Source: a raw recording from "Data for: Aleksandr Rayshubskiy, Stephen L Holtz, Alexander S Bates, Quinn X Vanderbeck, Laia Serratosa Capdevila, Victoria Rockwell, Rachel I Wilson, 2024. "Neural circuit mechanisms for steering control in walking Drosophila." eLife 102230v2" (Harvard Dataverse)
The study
The paper concerns neural control of steering in walking Drosophila. This part of the deposit holds 177 two-photon trials of the central complex, from four experimental and four control flies. Labels suggest GCaMP6f in E-PG compass neurons and the ATP-gated channel P2X2 in P-EN1 neurons; controls apparently lack the P-EN1 driver.

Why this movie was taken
It is one trial of that set, apparently made to test how activating P-EN1 neurons affects E-PG activity. The fly is living, inferred to be tethered on a ball. Top: green is inferred GCaMP6f (brighter when calcium rises), magenta the red detector (source unknown). Bottom: green dF/F of the same field, black-red-yellow-white for 0 to 2.9; baseline is each pixel's 20th percentile. 250 frames, 0.2421 s each, 0 to 60.5 s. Inferred puffs (substance presumably ATP, site unknown) at 8.1, 15.6, 27.0, 38.2, 48.6 and 58.1 s. Each frame averages 3 volumes of 16 planes (nominal step 5 µm), so depths overlap. Spatially smoothed, no motion correction, so brain movement can alter dF/F. Neuropil not named (possibly the ellipsoid body), orientation and scale unknown; walking not shown. The trial was not chosen for its content and may be uneventful.

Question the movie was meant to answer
Where in the field is the green signal high, how does this vary over the trial, and is any change related to the puff times?

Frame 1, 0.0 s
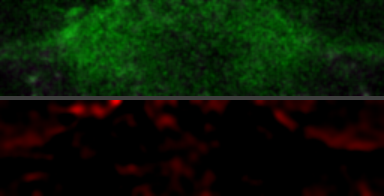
The E-PG compass neurons are close to their resting calcium level, with no single dominant bump of activity. Raw GCaMP6f signal, which also depends on expression and overlapping depths, is diffuse and strongest in two flanks of the neuropil around a dimmer middle. dF/F is low and scattered in small patches. Some of the broadest patches lie in the dim tissue beyond the flanks, where slight brain movement could produce them, so I would not read them as compass activity.

From other work, each E-PG neuron has dendrites in one wedge of the ellipsoid body and sends its axon to the protocerebral bridge and gall. Recurrent excitation and broad inhibition together normally sustain one local bump whose position tracks heading. P-EN1 neurons receive heading input in the bridge and turning signals, then project back to the ellipsoid body with an offset, so asymmetric P-EN1 activity pushes the bump around as the fly turns.

Flies lack native P2X receptors, so puffed ATP should depolarize mainly the P-EN1 cells carrying P2X2. If they drive E-PG neurons here, calcium should rise or relocate soon after each puff. The first comes at 8.1 s, so this frame shows the unstimulated circuit; whether the fly is walking is unknown.

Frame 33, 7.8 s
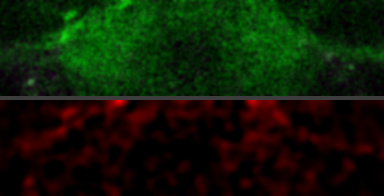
The E-PG population stays near resting calcium up to the first puff, with weak activity that shifts between the flanks and never builds into one strong bump. GCaMP6f dF/F is low in both flanks at 2.7 s. It then favours one flank from about 3.9 to 6.6 s while the opposite flank falls nearly silent, and by 7.8 s it has returned there, so both are slightly active. Raw fluorescence in the opposite flank dims and recovers in step.

This could be a faint compass signal drifting as the fly's heading changes, blurred by overlapping depths, but the changes barely exceed the frame-to-frame flicker and walking is unseen. The strongest patches hug the sharp outer edge of the neuropil, and the lateral bands come and go, which fits slight brain movement better than firing.

All of this precedes the 8.1 s puff, so P2X2 activation cannot explain it. A response to ATP must stand out from this spontaneous variation.

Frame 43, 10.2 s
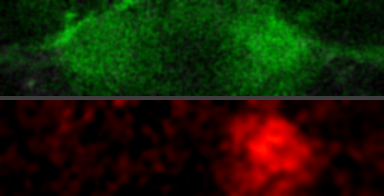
A compact group of E-PG neurons is now strongly active in the flank opposite the bright edge strand, the first clear bump of the trial. GCaMP6f dF/F there climbs from near silence at 9.7 s to roughly 1 at 10.2 s. The raw signal brightens to match, while the other flank stays low and the neuropil's borders hold nearly still, so this looks like a real calcium rise rather than movement.

The puff at 8.1 s coincided with something weaker. In the frames at 8.0 and 8.3 s the brain shifts, and the middle and lower parts of this flank brighten by about 30 to 50% even after allowing for that shift, so calcium did rise. By 8.5 s the brain had returned and the signal lay in the lower middle, fading by 9.7 s. Because this activity began together with the shift and with no measurable delay from the puff, a movement of the fly, perhaps a turn, explains it at least as well as ATP.

P2X2 channels open within milliseconds, so a bump about 2 s later is probably not direct drive. P-EN1 input may have relocated or destabilised the bump, which recurrent excitation then rebuilt, but an unseen turn or spontaneous recovery could do the same. One puff cannot decide.

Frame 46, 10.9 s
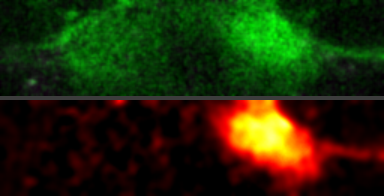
The E-PG bump is intensifying and sharpening. In the active flank, peak GCaMP6f dF/F climbs steadily from about 1.1 to 2.5 within 0.7 s, and raw fluorescence brightens with it. GCaMP6f responds faster than this, so the climb suggests firing that keeps building, as expected if active neurons recruit each other through recurrent excitation. Activity also concentrates toward the upper part of the flank while the lower part fades, consistent with competition between neighbouring cells, and it reaches the edge of the field, so part of the bump may lie outside. The opposite flank stays near silent; its raw signal does not change measurably, so if inhibition reaches it, those cells were already too quiet to show it.

From 10.7 s, calcium is also clearly raised in a thin process running laterally from this flank. It probably contains neurites of the active neurons, perhaps axons toward the gall, though slight movement could contribute.

The rise is now 2.8 s after the puff and still growing, which fits internal circuit dynamics or an unseen turn better than brief direct drive.

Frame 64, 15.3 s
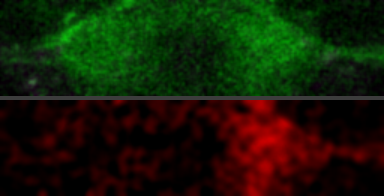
The E-PG bump holds for about four seconds, then collapses before the second puff. In the active flank, peak GCaMP6f dF/F reaches the top of the measured range, about 2.9, by 11.6 s and stays there to 14.3 s, while raw fluorescence still creeps up to about 13.8 s; it then eases and falls to roughly 0.7 at 15.3 s. Such a long plateau fits recurrent excitation keeping the same neurons firing, though a fly that keeps turning could also hold the amplitude high, since E-PG bumps grow with turning speed in other flies (PMC5440168). The final drop is about as fast as GCaMP6f can decay, so firing probably stopped or fell sharply.

The lateral process brightens and dims with the flank, strengthening the earlier reading that it carries neurites of these neurons, perhaps axons.

As the bump collapses, weak activity spreads into the lower flank. The opposite flank stays flat throughout, showing neither suppression during the bump nor release after it. No strong bump appears elsewhere, so it either died out or moved beyond the imaged region, perhaps during an unseen turn. Since the next puff comes at 15.6 s, ATP cannot have triggered this collapse if the inferred timing is right.

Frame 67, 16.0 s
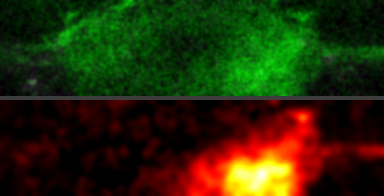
A new group of E-PG neurons fires strongly just after the second puff at 15.6 s, in the lower part of the flank whose upper part held the previous bump. GCaMP6f dF/F there is only about 0.5 at 15.6 s, jumps to nearly 2 by 15.8 s and approaches 2.9 at 16.0 s. Raw fluorescence brightens to match and landmarks barely move, so calcium really rose.

This onset, within a frame or two, is far faster than the slow build after the first puff and fits ATP opening P2X2 in P-EN1 cells that excite E-PG neurons. It also recalls the weak lower-middle signal at 8.5 s. However, activity was already sagging into the lower flank before the puff, so a bump in transit or an unseen turn could contribute.

By 16.0 s calcium also rises along the outer margin and lateral process, probably in neurites of recruited cells, though slight movement could brighten the marginal spot. The opposite flank does not change, so recruitment, and any inhibition the signal can report, stays on this side of the neuropil.

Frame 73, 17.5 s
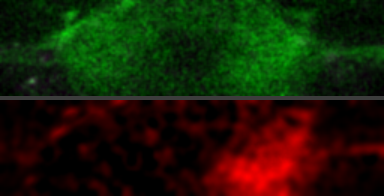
The E-PG burst peaks about 0.7 s after the second puff and then fades in place. In the lower flank, GCaMP6f dF/F reaches the top of its range at 16.3 s, holds briefly, then falls to roughly 2 by 16.8 s and about 1 by 17.5 s. Unlike the earlier four-second plateau, this brief pulse fits a short external drive, with ATP probably dispersing and P-EN1 excitation ending before recurrent excitation could hold the bump. An unseen turn carrying a bump through, partly beyond the field, remains possible. GCaMP6f decay also smooths the fall, so firing probably dropped earlier than the signal.

Calcium in the outer-margin strand and its upper spot rises and falls smoothly, peaking near 16.5 s, and the lateral process broadly follows. That makes neurites of recruited cells likelier than movement. The opposite flank stays flat and silent through the rise and fall, so the burst neither recruits nor visibly suppresses it.

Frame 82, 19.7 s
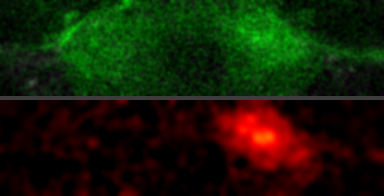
The E-PG population does not fall silent after the second burst. It regains a compact bump, now in the upper part of the same flank, where the four-second bump sat before the puff. GCaMP6f dF/F spreads weakly through the flank by 18.0 s and strengthens to about 1.4 in its middle and lower parts between 18.5 and 19.0 s. Activity then favours the upper part by 19.4 s, reaching about 1.5 at 19.7 s as the lower part darkens. Raw fluorescence shifts the same way, and landmarks hold still from 19.0 s.

The rebound begins at 18.5 s together with a brain shift lasting about two frames. The shift itself brightens the flank there, but the activity outlasts it, so some calcium rise is real. The fly probably moved at that moment, and the bump may have been re-formed or carried by a turn rather than by an after-effect of ATP.

The quick exchange fits neurons competing through shared inhibition, with recurrent excitation sustaining the winner. Both puffs have now been followed seconds later by an upper bump, perhaps P-EN1 displacement and then return, but the accompanying brain shift makes an unseen turn the stronger alternative here.

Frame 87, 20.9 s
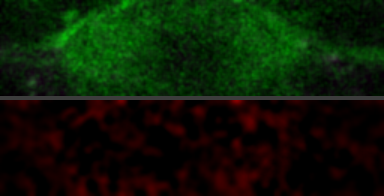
The upper-flank E-PG bump strengthens briefly and then shuts off, leaving the imaged population near its resting calcium level. Peak GCaMP6f dF/F climbs to about 2 by 20.2 s while the lower flank goes dark, as expected if a strong bump suppresses its neighbours through shared inhibition. It then drops to about 1.5 at 20.4 s, 0.5 at 20.7 s and baseline flicker at 20.9 s. Raw fluorescence falls with it and the main landmarks stay nearly in place, so movement cannot explain the loss. A fall this fast approaches the sensor's own decay, so firing probably stopped abruptly soon after 20.2 s.

No bump replaces it, and the opposite flank stays at its resting level throughout. The activity either died out or moved beyond the imaged region, perhaps with an unseen turn. With the collapse about 5 s after one puff and 6 s before the next, direct ATP drive is unlikely. The bump's short life also weakens my suggestion of a displaced bump returning to a stable position.

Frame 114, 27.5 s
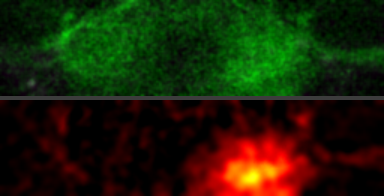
The E-PG neurons of the lower flank fire strongly again just after the third puff at 27.0 s, in much the same place as after the second. GCaMP6f dF/F stays at baseline flicker through 27.0 s, first rises at 27.2 s, to about 0.9, and exceeds 2 at 27.5 s, with raw fluorescence brightening to match. The marginal spot and lateral process light up too, as they did at 16.0 s, again suggesting that neurites of the same cells are recruited.

Before this, the flank produced only weak, short-lived activity without a puff: an upper bump near 0.9 at 21.9 s, gone by 23.1 s, and a more central one near 0.8 at 25.3 s, gone by 26.2 s. The circuit was therefore active but not holding a stable bump, or the bump moved in and out of the imaged region.

The burst arises from silence, within about 0.3 s of the puff and without any brain shift. With the repeated location, this strengthens the case for P-EN1 drive through P2X2: here no bump was drifting into place beforehand. A turn that happened to begin with the puff remains possible, but two such coincidences are less likely than one.

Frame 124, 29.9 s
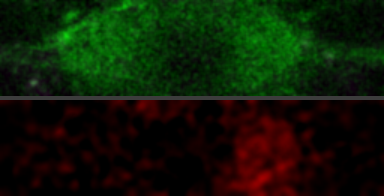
The lower-flank E-PG burst peaks about 0.7 to 0.9 s after the third puff and then collapses, much as the second did. GCaMP6f dF/F climbs from about 2 at 27.5 s to roughly 2.5 at 27.9 s, then falls to about 1.8 at 28.2 s and 0.6 by 28.7 s, a drop near the sensor's own decay, so firing probably fell sharply around 28 s.

Calcium in the outer-margin strand and lateral process rises with the burst and is nearly gone by 28.7 s. The marginal spot stays bright at 28.2 s while the core is already fading, as expected if neurites of the same cells lag slightly.

Two puffs have now been followed by similar brief pulses in the same place, which favours a short P-EN1 drive through P2X2 over chance turns, though walking is unseen and the first puff gave only a weak response.

Afterwards the flank keeps weak, diffuse activity near 0.5 that reaches its upper part. It resembles the state before the 19 s rebound, but no bump has rebuilt by 29.9 s. The opposite flank stays flat from burst to tail, so the pulse leaves no visible trace of inhibition there.

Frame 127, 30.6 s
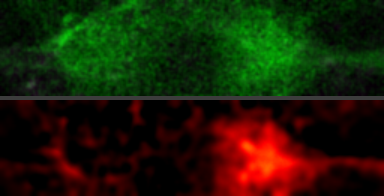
The E-PG neurons in the active flank fire strongly again without a new puff. GCaMP6f dF/F there flickers around 0.5 through 30.4 s, then jumps to about 1.4 at 30.6 s. The rise is broad, centred in the middle of the flank and spreading into its lower part. The brain shifted in this frame, as the displaced landmarks and new band on the opposite flank's outer edge show, so the lateral process may be brightened partly by movement. The core of the flank also brightens in the raw signal, by far more than this small shift can produce, so calcium did rise.

At 3.6 s after the third puff, direct P2X2 drive is unlikely. The second puff's burst was also followed by a rebound after about 3 s, and that one too began with a brain shift, at 18.5 s. Weak activity at 8.0 to 8.3 s came with the same kind of shift. Brain shifts of this size probably mark movements of the fly, so a turn, or the stronger compass activity that comes with turning in other flies (PMC5440168), explains these rebounds at least as well as a ring re-forming its bump after perturbation. Weaker bumps also arose near 22 and 25 s with no shift or puff, so recurrent dynamics may still contribute.

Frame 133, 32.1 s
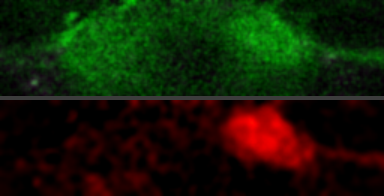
The E-PG bump is settling into the upper part of the flank while cells in the lower part drop out. GCaMP6f dF/F peaks near 1.7 at 30.9 s, when activity still spans most of the flank. The lower part then dims to silence, and by 32.1 s a compact upper bump of about 0.9 remains, with raw fluorescence narrowing to the same place. Its persistence after the brief shift confirms that calcium really rose at 30.6 s.

The decline since 30.9 s is slower than GCaMP6f's own decay, so the upper cells are probably still firing at a reduced rate. Recurrent excitation could sustain them while shared inhibition silences their neighbours. The lateral process stays faintly raised alongside the upper bump after the brain has returned, so its brightness at 30.6 s was not only movement; it again follows the flank as neurites of these cells would.

A lower-to-upper shift also followed the second puff, at a similar delay of about 4 s. That repetition modestly favours a circuit re-forming its bump after P-EN1 perturbation, though the fly could equally have turned, and similar upper activity arose near 22 s without a new puff.

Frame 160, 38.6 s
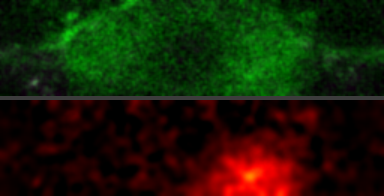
E-PG neurons of the lower flank fire again just after the fourth puff at 38.2 s, while the upper cells fall near baseline. The upper bump had held steady, with GCaMP6f dF/F near 1.1 and the lateral process faintly raised, until 33.8 s. It then dropped to about 0.6 by 34.3 s and lingered weakly, near 0.4, up to the puff, with little activity in the lower flank. At 38.4 s the upper bump dims while the lower flank is still quiet; by 38.6 s lower-flank dF/F is about 1.6 and runs off the field edge. Raw fluorescence brightens without a brain shift, so calcium really rose.

This third recruitment of the same region, 0.3 to 0.5 s after the puff, strengthens the case for P-EN1 drive through P2X2. The loss of the upper bump as the lower cells come on suggests that the new activity displaces the old one through shared inhibition, as a network that permits only one bump should, although a bump this weak could also have lapsed by itself. An unseen turn remains possible. The lateral process is not yet raised, unlike 0.4 s after the second puff, so recruitment is weaker or earlier in its rise.

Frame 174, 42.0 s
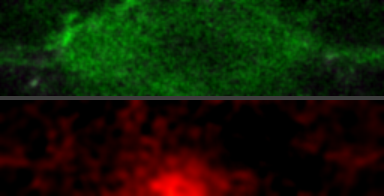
The fourth E-PG burst is another brief pulse, but this time the rebound moves out of the flank instead of settling in its upper part. Lower-flank GCaMP6f dF/F reaches about 2.4 at 39.1 s, 0.9 s after the puff, with the lateral process faintly raised, so the 38.6 s frame caught the rise early. It falls to about 0.9 by 39.8 s and 0.6 by 40.3 s, much like the second and third bursts, which supports short P-EN1 drive through P2X2.

The flank rebounds to about 1.2 at 40.8 s, again at the moment of a brain shift and by more than the shift can explain. Activity then stretches through the lower middle at 41.5 s and by 42.0 s forms a bump there near 1.1, while the flank goes dark, as shared inhibition would predict. The order repeats the weak episode at 8.0 to 8.5 s: a brain shift, mid-flank calcium, then the lower middle. Recruitment of neighbouring cells looks like a bump carried along the compass, probably as the fly turned. This different outcome weakens the idea that the circuit returns to a fixed upper position after P-EN1 perturbation.

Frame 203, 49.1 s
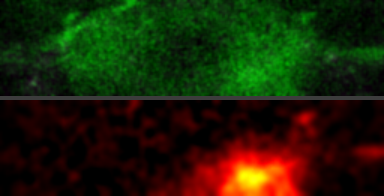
The E-PG neurons of the lower flank fire strongly just after the fifth puff at 48.6 s, the fourth successive puff to recruit this region. GCaMP6f dF/F there is low through 48.6 s apart from a faint patch at 48.4 s, climbs to about 1 at 48.8 s and 2.1 at 49.1 s, with raw fluorescence brightening to match and no brain shift. The marginal spot and lateral process rise too, while the opposite flank is unchanged.

Beforehand the lower-middle bump had returned to the lower flank by 43.2 s, near 1, and faded to about 0.5 at 44.5 s. At 45.9 to 46.2 s the lower flank brightened again to about 1 as the brain shifted, and activity then slid into the lower middle by 46.7 s. This repeats the sequence of 40.8 to 42.0 s with no recent puff, so such excursions probably accompany movements of the fly. The bump thus wandered back and forth rather than travelling on around the compass.

Puffs now lead to the same place from different starting states, which fits ATP driving a particular P-EN1 subset better than a fixed offset from the existing bump. However, the bumps at 43.2 and 46 s show these cells also activate without a puff, though more weakly.

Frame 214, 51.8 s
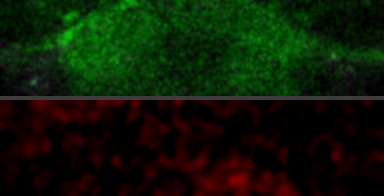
The fifth E-PG burst is another brief pulse that ends without forming a lasting bump. Lower-flank GCaMP6f dF/F reaches about 2.5 at 49.6 s, 1.0 s after the puff, and halves by 50.1 s, close to the sensor's own decay, so firing probably fell sharply. The marginal spot, outer-margin strand and lateral process rise and fade with it, again as expected of neurites of the same cells. Four similar pulses in one place strongly suggest brief P-EN1 drive through P2X2, though walking remains unseen.

A tail near 0.8 to 0.9 then decays more slowly than the sensor, implying residual firing, and stretches weakly toward the upper flank at 50.8 s. By 51.8 s only a faint patch, about 0.5, remains near the lower middle. The opposite flank has stayed flat throughout, so the burst's end is not followed by any visible release from inhibition there.

Rebounds followed the second to fourth puffs after roughly 2.6 to 3.6 s, each starting with a brain shift. At 3.2 s after this puff neither a rebound nor a shift has occurred, which fits rebounds that depend on the fly moving rather than on a fixed recovery of the circuit.

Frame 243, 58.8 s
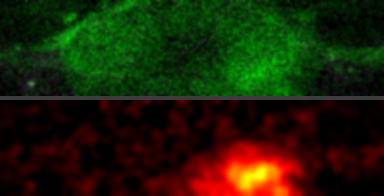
The E-PG neurons of the lower flank fire strongly again just after the sixth puff at 58.1 s, the fifth successive puff to be followed by activity there. GCaMP6f dF/F stays near silence through 58.3 s, reaches about 0.9 at 58.6 s and 2.1 at 58.8 s, and raw fluorescence brightens to match without a brain shift. The lateral process and marginal spot are only slightly raised, as expected this early in the rise, and the opposite flank shows no measurable change.

Weak activity before this strengthened across the lower middle and lower flank by 54.2 s. It then moved away from the flank, forming a bump in the lower middle from 54.4 s that reached about 1.3 to 1.4 by 55.4 s while the flank went dark, and faded by 57.6 s. That bump arose 5.8 s after the fifth puff and, unlike earlier rebounds, without a brain shift, which weakens the idea of a rebound at a fixed delay and shows that bumps can also form or travel while the brain is still.

Recruitment from a silent field, with the rise beginning only after the puff, best fits P-EN1 drive through P2X2, but walking is unseen, and only control flies could exclude other effects of puffing.

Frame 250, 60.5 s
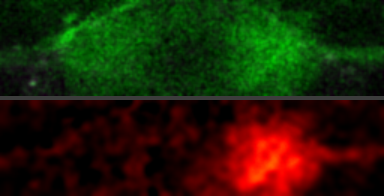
The sixth E-PG burst ends as another brief pulse, followed quickly by a rebound that spreads up the flank. Lower-flank GCaMP6f dF/F peaks near 2.4 at 59.0 s, 0.9 s after the puff, and falls to about 1 by 59.8 s, nearly as fast as the sensor decays, so firing probably dropped sharply. The marginal spot and lateral process brighten from 59.0 s, as they did in the earlier bursts.

By 60.3 s the flank climbs again without a new puff, and by 60.5 s activity near 1.4 is broad and centred in mid-flank. Raw fluorescence brightens there too, so calcium rose, and this time the brain does not shift. Residual activity may have reignited a bump through recurrent excitation, or the fly turned without moving its brain; recording ends before the bump settles.

Puffs two to six thus share a place, a first rise within about 0.5 s and a peak delay of about 0.7 to 1 s, strongly suggesting P-EN1 drive through P2X2. The first puff's weak response and the spontaneous bumps still call for walking data and controls.

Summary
E-PG neurons form a compass network in which recurrent excitation and broad inhibition normally sustain one local activity bump. P-EN1 neurons can move it through their offset projections (PMC5440168). Here E-PG calcium was low and patchy until 8 s. The first puff coincided with a brain shift and only weak activity; a bump then grew in the upper part of one flank from about 10 s, stayed at the top of the measured range from 11.6 to 14.3 s and collapsed by 15.3 s. Within about 0.5 s of each later puff, neurons in the lower part of that flank began to fire a brief pulse, peaking at about 16.3, 27.9, 39.1, 49.6 and 59.0 s, then mostly fading within about a second. This fits ATP opening P2X2 in P-EN1 cells that excite these E-PG neurons. Between pulses, weaker bumps formed in the upper flank (19.7, 30.9–33.8 s), lower flank (43.2, 46.2 s), lower middle (42.0, 55.4 s) or mid-flank (60.5 s). Several began as the brain shifted, so the fly probably moved. The opposite flank never held a bump and did not measurably dim.

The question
The movie answers this well for place and timing, less for cause. GCaMP6f is highest in the upper part of one flank from 11.6 to 14.3 s, and in its lower part just after puffs two to six. The lower flank is silent or weakly active before those puffs, first rises within about 0.5 s and peaks 0.7–1.0 s after each, from different starting states and without brain shifts, so the relation to puff times is very likely real. Single trials of three other flies with P2X2 in P-EN1 also gave pulses at one place within about 1 s of most puffs, one fly missing its first. One control trial without the driver lit no place consistently over seven puffs. Against a strict link, the first puff here gave only weak, shift-linked activity (8.0–8.5 s), and bumps also arose well away from puffs (42.0, 46.2, 55.4 s). Puff times are inferred, walking is unseen, and one control trial, with delivery unknown, does not settle the cause.

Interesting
1. Pulses recur in one place whether the preceding bump was elsewhere or absent. ATP may reach a particular P-EN1 subset, rather than shifting the existing bump by a fixed offset. Moderately confident, since other flies also show a repeated site. Move the pipette or stimulate individual P-EN1 columns, imaging the whole ring: the site should follow the cells driven.

2. At the fourth puff the weak upper bump dims (38.4 s) as the lower cells come on (38.6 s), while the distant flank stays flat. The driven activity may displace an existing bump through shared inhibition, perhaps via ring or Δ7 neurons, which cells already at rest cannot reveal. Low to moderate confidence, as the bump was weak. Puff during strong bumps, then silence candidate inhibitory neurons: both bumps should then coexist.

3. Rebounds after the second to fourth puffs (18.5, 30.6, 40.8 s) each start with a brain shift, as does similar activity at 8.0 and 45.9 s. They may reflect the fly moving or turning rather than circuit recovery. Moderately confident of the link, not of the cause: activity at 54.4 and 60.3 s came without a shift. Repeat puffs in darkness with ball tracking, and compare bump strength and position with turning and heading.

